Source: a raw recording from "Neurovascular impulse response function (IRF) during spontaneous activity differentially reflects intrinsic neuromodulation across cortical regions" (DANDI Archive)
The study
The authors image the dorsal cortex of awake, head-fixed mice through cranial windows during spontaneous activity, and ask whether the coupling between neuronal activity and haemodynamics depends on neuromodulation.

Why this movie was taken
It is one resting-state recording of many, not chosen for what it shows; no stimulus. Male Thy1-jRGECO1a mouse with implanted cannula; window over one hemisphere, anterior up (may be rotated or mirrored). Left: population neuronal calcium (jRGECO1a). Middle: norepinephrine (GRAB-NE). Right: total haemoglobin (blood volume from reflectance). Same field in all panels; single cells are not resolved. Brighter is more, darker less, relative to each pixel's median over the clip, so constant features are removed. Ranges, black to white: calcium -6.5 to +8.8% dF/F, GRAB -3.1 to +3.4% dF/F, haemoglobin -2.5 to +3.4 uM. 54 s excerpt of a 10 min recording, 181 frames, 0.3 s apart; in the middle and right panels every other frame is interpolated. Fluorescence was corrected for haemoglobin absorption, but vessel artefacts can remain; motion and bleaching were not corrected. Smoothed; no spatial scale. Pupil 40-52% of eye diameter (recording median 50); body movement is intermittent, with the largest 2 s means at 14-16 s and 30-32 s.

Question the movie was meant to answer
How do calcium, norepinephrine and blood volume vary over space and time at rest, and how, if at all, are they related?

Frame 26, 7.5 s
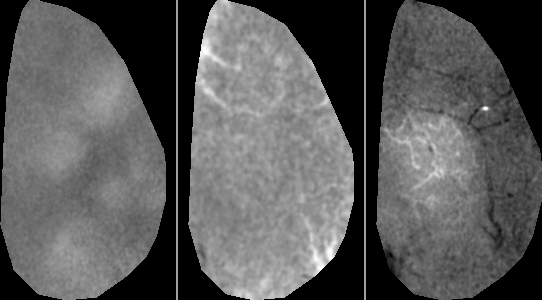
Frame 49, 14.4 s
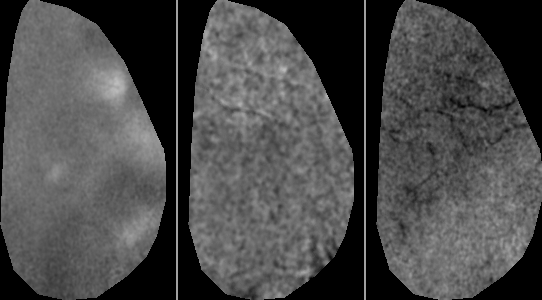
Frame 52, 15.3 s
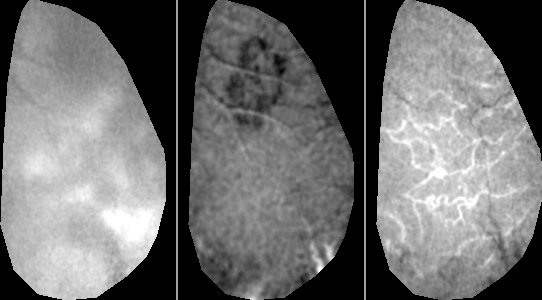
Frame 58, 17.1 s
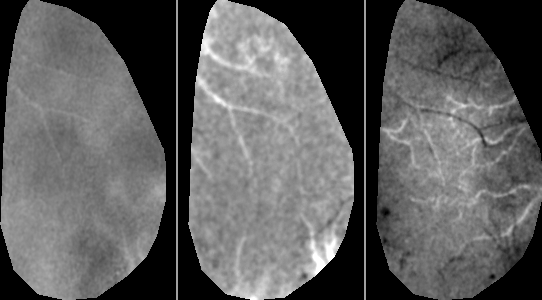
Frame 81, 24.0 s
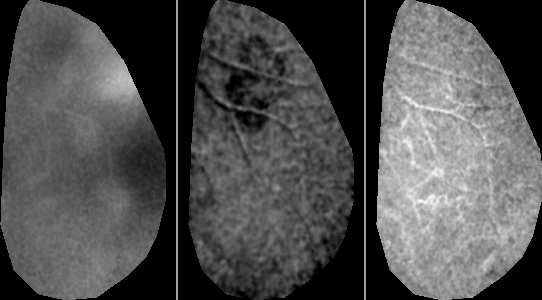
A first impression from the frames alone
One sharp vascular border is used twice with opposite polarity: centre full and flank empty at 7.5 s, centre empty and flank full at 39.9 s. Seen: the blood-volume map has an abrupt curved edge at 7.5 s, and an edge at nearly the same place at 39.9 s with the sign reversed. Calcium at those times is patchy and has no edge of the same shape. Known: dilation spreads along arterial trees, and pial territories meet at watersheds. Inference: the vascular bed may turn smooth neuronal patches into discrete supply or drainage compartments. Local coupling would then be limited by vascular anatomy as well as by neurons, and pixelwise coupling would change abruptly at the border whatever the neuromodulator level. A cortical area border lying under the vessel is the main alternative.

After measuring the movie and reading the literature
Blood volume flips sides across one large vessel
In a resting mouse brain, blood volume was at times high on one side of a large surface vessel and low on the other, and later the reverse; in 8 of 9 such episodes nerve activity had tilted the same way 1-2 s earlier, and averaged along the vessel the edge was no sharper than elsewhere once the vessel itself was left out.

What could not be tested comes first: whether the vessel is an artery or a vein, whether a cortical area border lies beneath it, and whether the edge is optical. These need the raw two-wavelength images, a flow map and an atlas, and the full 10 min recording was not available.

Seen: blood volume changes sides across the large curved vessel. At frame 25 the centre is +1.6 uM and the flank -0.1; at frame 133 the centre is -1.0 and the flank +1.1. The named frames 26 and 134 are interpolated, but the measured neighbours agree. There are nine episodes in 54 s, seven centre-full and two flank-full, and both signs recur at the same vessel in two of two other recordings of this mouse.

The border is not neuronally neutral. In 8 of 9 episodes calcium beside the vessel had tilted the same way about 1-2 s before (p=0.032 against time shifts), in 851 in 6 of 7 (p=0.071), but under noradrenergic blockade in only 6 of 9 (p=0.25), so the claim is limited to resting recordings of one mouse and is marginal in the second. A 7% central calcium burst precedes the first event, and flank activity with a quiet centre precedes the second. A single local response predicts the step (r=0.70, 0.45, 0.75), but only after removing the shared signal; without that it had the wrong sign in two of three recordings, and it predicts less than half of the size of either event.

The compartment reading mostly fails. With the vessel core excluded, the jump averaged along the line is no sharper than at random places in four of four recordings tested, although injected steps of the same size were detected at 116, 98 and 149 of 150 places in the three from this mouse. When the window may include the vessel the edge is significant: a thin vessel signal on a graded slope looks like a cliff. What resists is the upper arc at frames 27 and 29, sharper than random lines with the vessel excluded (p=0.013, 0.033, uncorrected), but not at frames 131-135. The reversed event therefore does not show the same sharp edge. Over time the arc test was too weak to decide (31 of 150 injections found).

Excerpting and median subtraction make 'full' and 'empty' relative to this clip; they cannot produce the change of sign. Correction crosstalk may add to the vessel line.

The nearest opened paper (PMC10592480) already has delayed local coupling with a vascular imprint. The source paper was not found, and the record does not mention this border. I score it as an ordinary case with one small open question.

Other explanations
1. Vascular compartment: supply or drainage limited at this line. About 17%. For: sharp vessel-excluded arc edge at frames 27 and 29, flat plateaus, model underprediction. Against: no excess sharpness averaged along the line in 4 of 4 recordings tested; vessel, centre and flank largely move together (r=0.89-0.98). No artery/vein or flow map, so not testable directly.
2. Optical: an absorbing surface vessel limits lateral light mixing and sharpens a smooth gradient. About 12%. Consistent with edges beside the vessel; not testable without raw 525/625 nm images.
3. Motion or absorption-correction residue. About 4% for the reversal, which extends 25-40 px either side; plausible for part of the thin ridge, since vessel relief appears in calcium and GRAB and HbT and calcium ridges correlate at 0.20-0.49.
4. Display, median subtraction or interpolation. About 2%. Statistics used the non-interpolated frames; median subtraction can shift the zero, so absolute 'full/empty' is relative to this 54 s clip, but it cannot make the step change sign over time. Haemoglobin crosstalk into calcium cannot be wholly excluded from corrected maps.

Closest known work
Nearest opened: PMC10592480 (passages). Same: awake mouse cortex-wide neural and HbT imaging, HbT following neural activity with about 1.5 s lag, hemodynamic maps slightly broader, 'consistent with the spatial distribution of cortical vascular architecture'. Differs: no border or polarity reversal at a vessel in the passages read. Left as new: only the location, a recurrent two-signed step at one large vessel, and an unexplained sharp arc in 2 frames.
PMC4922613 (opened, passages): local plus global hemodynamic components; model weights differ strongly between vessels and nearby pixels. Differs: visual stimulation, no border.
PMC11931294 (opened, passages): HbT in a large draining vein falls early at locomotion, unlike vessels in the whisker region. Differs: locomotion-triggered, no border.
PMC11177117 (opened, passages): two-fluorophore, 525/625 nm imaging method. No such border in the passages read.
PMC7596697 (not opened; abstract): penetrating arterioles as vascular units with little flow sharing; finer scale.

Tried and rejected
Mean-gradient maps: dominated by individual vessels. Vessel-excluded sharpness along the whole line: null in main, 851, 855 and 866, with injections detected at 116/150, 98/150 and 149/150 in the first three. Sliding-offset sharpness: positive in main (p=0.017), 851 (p=0.008) and 855 (p=0.050), but it admits the vessel core. Arc-only sharpness over time: null, but injections detected at only about 30/150, so uninformative. Uniform IRF with global signal left in: wrong sign in main and 851. Episode threshold lowered to 0.25 uM: calcium tilt same sign 16/18 main, 13/14 in 851 and 5/6 in 855 (p=0.08). Limits: hand-traced vessel; positional p values, no correction for multiple tests; 54 s per recording; no atlas registration or vessel class.

